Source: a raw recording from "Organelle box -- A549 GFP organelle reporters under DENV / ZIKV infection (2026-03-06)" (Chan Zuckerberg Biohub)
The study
Live A549 human lung adenocarcinoma cells, each well carrying one GFP-tagged organelle marker (MAP4, TOMM70, VPS35, ATG101, ATP1B3 or PEX3), were imaged in 3D every 6 h on a spinning-disk confocal, in two uninfected wells, a Dengue-virus well and a Zika-virus well per marker.

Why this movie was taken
It is one of 8 PEX3 fields from the Zika well (D6), part of a collection for comparing organelles and cell appearance with and without virus; it was not chosen for what it shows. Left: GFP-tagged PEX3, marking peroxisomes, as a maximum projection that may not span the full cell depth (gamma 0.7, fixed contrast, brightest parts can saturate). Right: label-free phase, one plane, reconstructed from brightfield. Four frames, at 0, 6, 12 and 18 h after the first; filming began a few hours after virus was added (exact time and dose not given). 0.353 µm per pixel. No channel reports which cells are infected. Cells can move, divide or detach unseen between frames; bleaching, drift and focus are uncorrected. Fields of one well may overlap and are not independent replicates.

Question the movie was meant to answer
In a Zika-exposed well, do the brightness, number or arrangement of the PEX3-GFP signal, or the cells' shape and density, change over 18 h, and does any change differ from uninfected wells?

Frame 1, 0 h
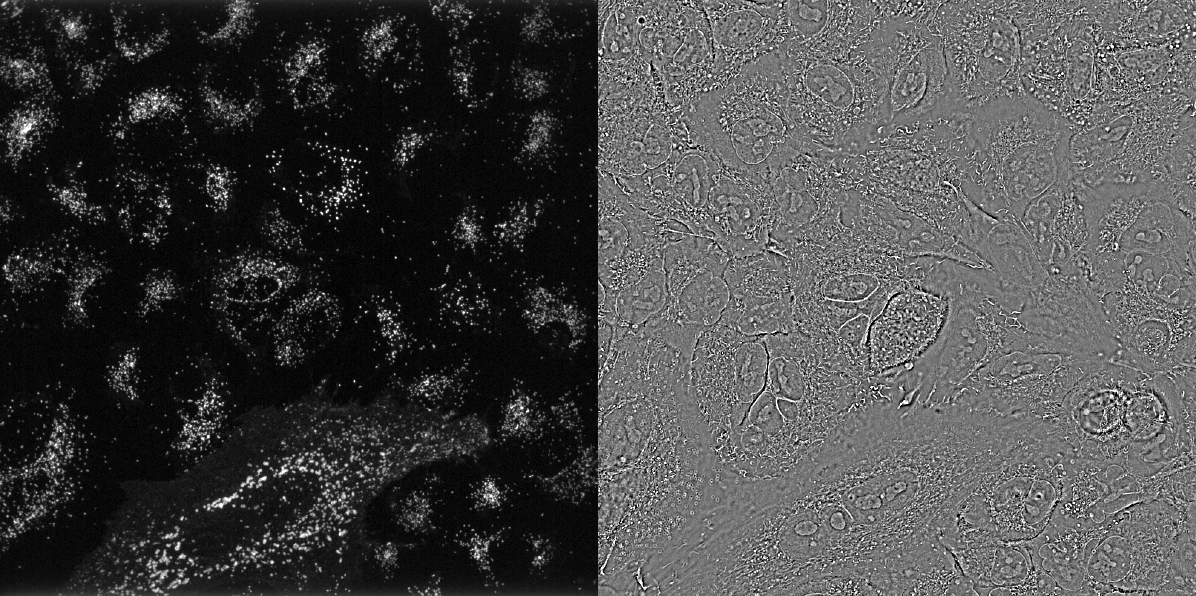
These A549 lung epithelial cells carry GFP on PEX3, a peroxisomal membrane protein that docks the chaperone PEX19 so that other membrane proteins can be inserted. Peroxisomes oxidise fatty acids, make ether lipids, handle hydrogen peroxide, and host some of the antiviral adaptor MAVS. In other work, Zika infection depleted peroxisomes, as seen at 48 h in U251 cells [PMC6678468], and its capsid binds PEX19, although capsid lowered peroxisome number in A549 cells even without that binding [PMC8874546]. So the experiment asks whether Zika exposure changes their number, brightness or placement.

At this first time point, a few hours after virus addition, the cells form a nearly confluent, mostly flat sheet with clear nuclei and nucleoli. Most cells hold many small, separate peroxisomes, gathered beside or around the nucleus, probably by microtubule transport toward the centrosome. Cells already differ: one has sparser, larger puncta, and another, apparently multinucleate, shows PEX3 signal tracing a nuclear rim, either peroxisomes lining the nucleus or some PEX3 in the nuclear envelope. A giant cell with large, lobed nuclei, probably two, carries large, bright puncta plus diffuse signal, suggesting higher PEX3-GFP expression with some outside peroxisomes. One compact granular cell, with peroxisomes spread through it and no clear nucleus, and a rounded pair, possibly finishing division or dying, interrupt the sheet.

This variety is the baseline; none of it identifies an infected cell, and Zika's effect can be judged only against the uninfected wells.

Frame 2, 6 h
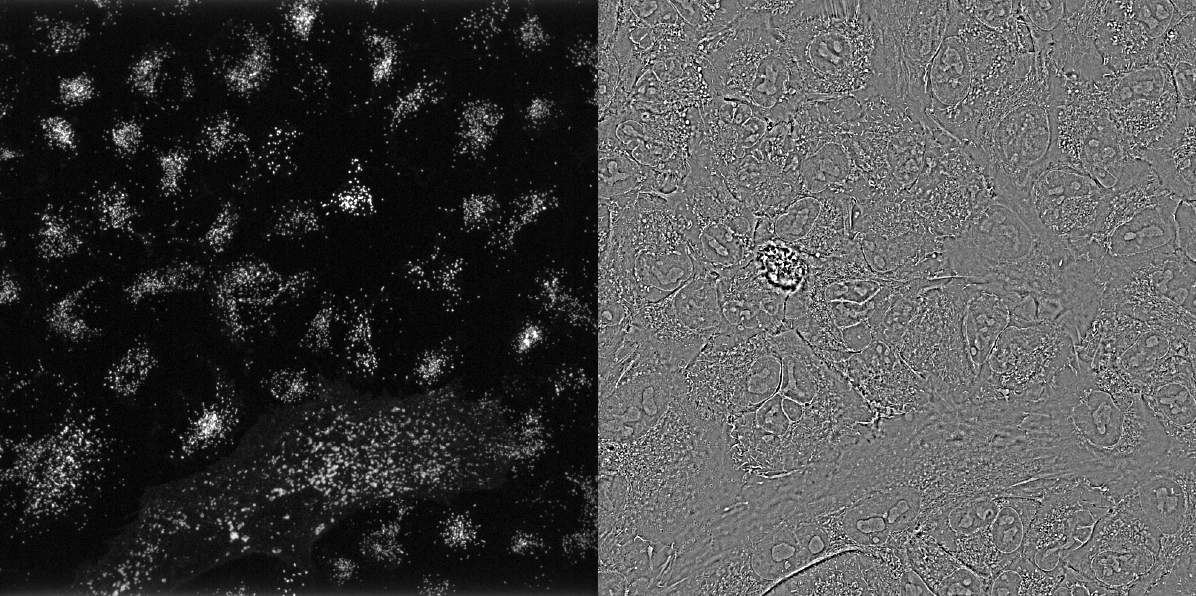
The cells keep their peroxisomes over these 6 h, with no field-wide loss of PEX3 puncta or brightness, and the sheet stays nearly confluent. Several cells now hold tighter clusters beside the nucleus. The clearest is a cell with several closely packed nuclei: the share of its nearby PEX3 signal lying within 4 µm of the cluster's centre rises from about 31% to 54%. This probably reflects transport along microtubules toward the centrosome, though virus-driven rearrangement remains possible.

The cell with sparse, large puncta has been replaced by two neighbouring groups of similar puncta, one compact and one looser. It may have divided and shared its peroxisomes, but the division itself went unseen. The nuclear-rim cell now shows a beaded row of puncta along one side of a nucleus, where it faces its neighbour, favouring peroxisomes lining the nucleus over PEX3 in its envelope.

The giant cell survives and keeps its diffuse signal; its puncta, previously around its nuclei, now gather mostly to one side and their peak brightness has fallen. Flat cells occupy the rounded pair's place, consistent with daughters respreading, or with neighbours filling in after loss. Flat cells with clear nuclei and separate peroxisome groups also occupy the compact granular cell's place, so it probably respread, perhaps after dividing. A coarsely granular rounded cell has appeared about 50 µm away, beyond the multinucleate nuclear-rim cell. It is probably a different cell, rounding up or dying.

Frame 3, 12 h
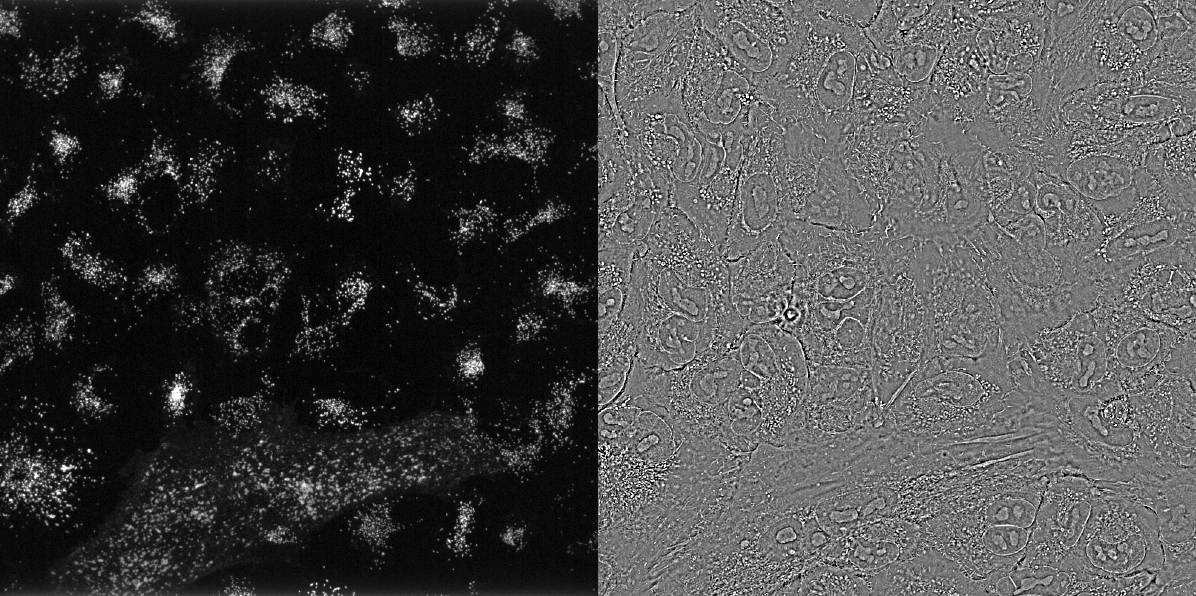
The cells still hold abundant, separate peroxisomes at 12 h, with no field-wide loss of PEX3 puncta. What changes is placement, and more cells now pack peroxisomes densely: bright, compact groups number about 16 of 53, against 11 six hours ago. In the cell with several packed nuclei, about 70% of the nearby PEX3 signal now lies within 4 µm of the cluster's centre, with a broad zone of refractile vesicles around it. Other cells stay loose: one outlines an oval nucleus with peroxisomes, and the nuclear-rim cell, now clearly multinucleate, has them threaded through the clefts between its nuclei. Centrosome-directed transport and changing cell shape are enough to explain this mixture, though a viral effect in some cells isn't excluded.

The giant cell's peroxisomes have redispersed along its body, so their earlier one-sided gathering was reversible; fewer large puncta remain, and its diffuse signal persists. The compact group of large puncta has probably stretched into two adjoining lobes beside one nucleus, while the looser group remains nearby but dimmer.

The rounded granular cell is gone, leaving only a small, shrunken refractile body nearby. This favours death over division, without revealing the cause. The surrounding sheet remains nearly confluent, with no widespread rounding.

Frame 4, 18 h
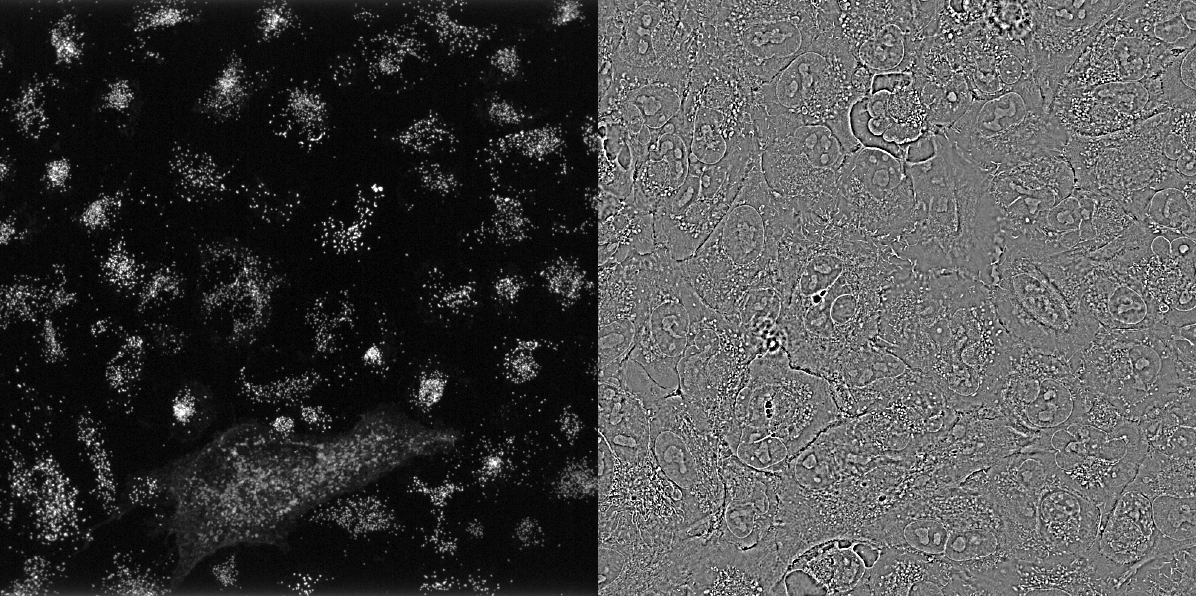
The cells keep abundant PEX3-positive peroxisomes through 18 h, so this field still gives no sign of a general depletion. Their arrangement remains mixed, with tight clusters beside the nucleus in some cells and loose, branched or nucleus-surrounding groups in others. In the cell with several packed nuclei, tightening continues: about 82% of the nearby PEX3 signal lies within 4 µm of the cluster's centre, and refractile vesicles curve around it.

The giant cell has changed most. It has pulled in both ends, losing about 40% of its visible area, and its peroxisomes sit closer together against a diffuse signal about 50% stronger. Summed over the cell, that diffuse signal hardly changes, so retraction and thickening can explain it without more PEX3 leaving peroxisomes.

The sheet now contains two newly rounded or retracting cells, edged by strong phase halos where gaps have opened. Both still hold many peroxisomes, so they haven't lost them while shrinking. The upper one has a lobed, bleb-like margin and the lower one still shows a nucleus, which favour retraction or early injury over mitotic rounding; the cause, viral or not, is unreported. A coarsely granular, refractile body also appears at the field's edge, possibly another dying cell. Near the earlier shrunken body lies a cluster of refractile fragments, consistent with cell breakdown.

Most cells stay flat and attached; only comparison with uninfected wells could link these local changes to Zika.

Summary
These A549 cells keep peroxisomes as many separate organelles, probably carried by microtubules and often gathered beside the nucleus. PEX3 sits in their membrane and helps insert other membrane proteins. At 0 h the cells already differed in peroxisome number, size and placement. Bright, compact juxtanuclear groups became more common, from about 8 of 54 groups at 0 h to 17 of 56 at 18 h, but loose and nucleus-surrounding arrangements persisted beside them. One cell with several packed nuclei tightened its cluster throughout: half its nearby PEX3 signal lay within 5.7 µm of the cluster's centre at 0 h and within 2.6 µm at 18 h.

A giant cell with large, lobed nuclei, probably two, survived throughout. Its peroxisomes gathered mostly to one side at 6 h, spread along the cell by 12 h and drew closer together as it retracted by 18 h. The diffuse PEX3 signal then rose about 50% while visible area fell about 40%, as expected if the cell thickened. One granular cell probably died: a rounded cell lay nearby at 6 h, a shrunken body at 12 h and refractile fragments at 18 h. Two other cells were rounding or retracting at 18 h, still with peroxisomes, and another granular body lay at the field's edge. The remaining sheet stayed flat and nearly confluent.

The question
The movie answers the question partly. Outside the giant cell, resolved puncta stayed near 3,000 (3,059 at 0 h, 2,947 at 18 h), puncta per group changed little (57 to 53), and mean signal rose about 16%, so there is no field-wide loss. Limited depth, saturation, merging of crowded puncta and uncorrected focus could hide modest changes. Clustering rose modestly. Density held at about 54 peroxisome groups per field, with a few cells rounding or dying.

Four uninfected fields from two wells show no clear difference in kind. At 18 h their puncta per group were 54 to 60, and bright, compact groups made up 20 to 30%, against 30% here and 34% in a second field of the same Zika well. That second field fell from 61 to 47 puncta per group, but tight packing merges puncta, and it is not an independent replicate. Rounded, granular cells also occur without virus, although the second Zika field has more of them. The uninfected fields began with gaps and filled in, while the Zika fields began nearly full, so crowding is confounded with virus. With no infection marker, unknown dose and one Zika well, a Zika effect is not shown; later or infected-cell-specific effects remain possible.

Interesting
First, the giant cell's peroxisomes look large and bright at 0 h but finer by 12 to 18 h: puncta above 3 µm² fall from about 41% to 27% of punctate area and peak contrast drops by about 40%, while peak contrast elsewhere in the field holds. Fission, or loss of PEX3-GFP from peroxisomes, could explain this; confidence is moderate for the change, low for the cause, because cell thickness also changed. Frequent 3D imaging with PMP70, ER and mitochondrial markers would test it.

Second, sparse, large puncta occur in one cell at 0 h and in neighbouring groups from 6 h. Daughters may inherit a state of low peroxisome division or altered PEX3 expression. I am moderately sure the phenotype persists, less sure of lineage. Track cells every few minutes, then stain PEX11β, DRP1 and PMP70.

Third, the steadily tightening cluster lies where flaviviruses gather ER into perinuclear replication compartments, which rise from about 16 h after Zika infection in other cells [PMC10754076]; hepatitis C virus recruits peroxisomes near its replication complexes [PMC10551450]. Ordinary gathering at the centrosome is at least as likely, since uninfected cells also hold tight clusters; confidence in a viral cause is low. Viral-antigen, ER and centrosome labels in the same cells would separate these. The dark bodies in two multinucleate cells at 18 h sit in or beside the clefts where nuclei meet, some distance from the fragments, so they are weak evidence for engulfed debris.

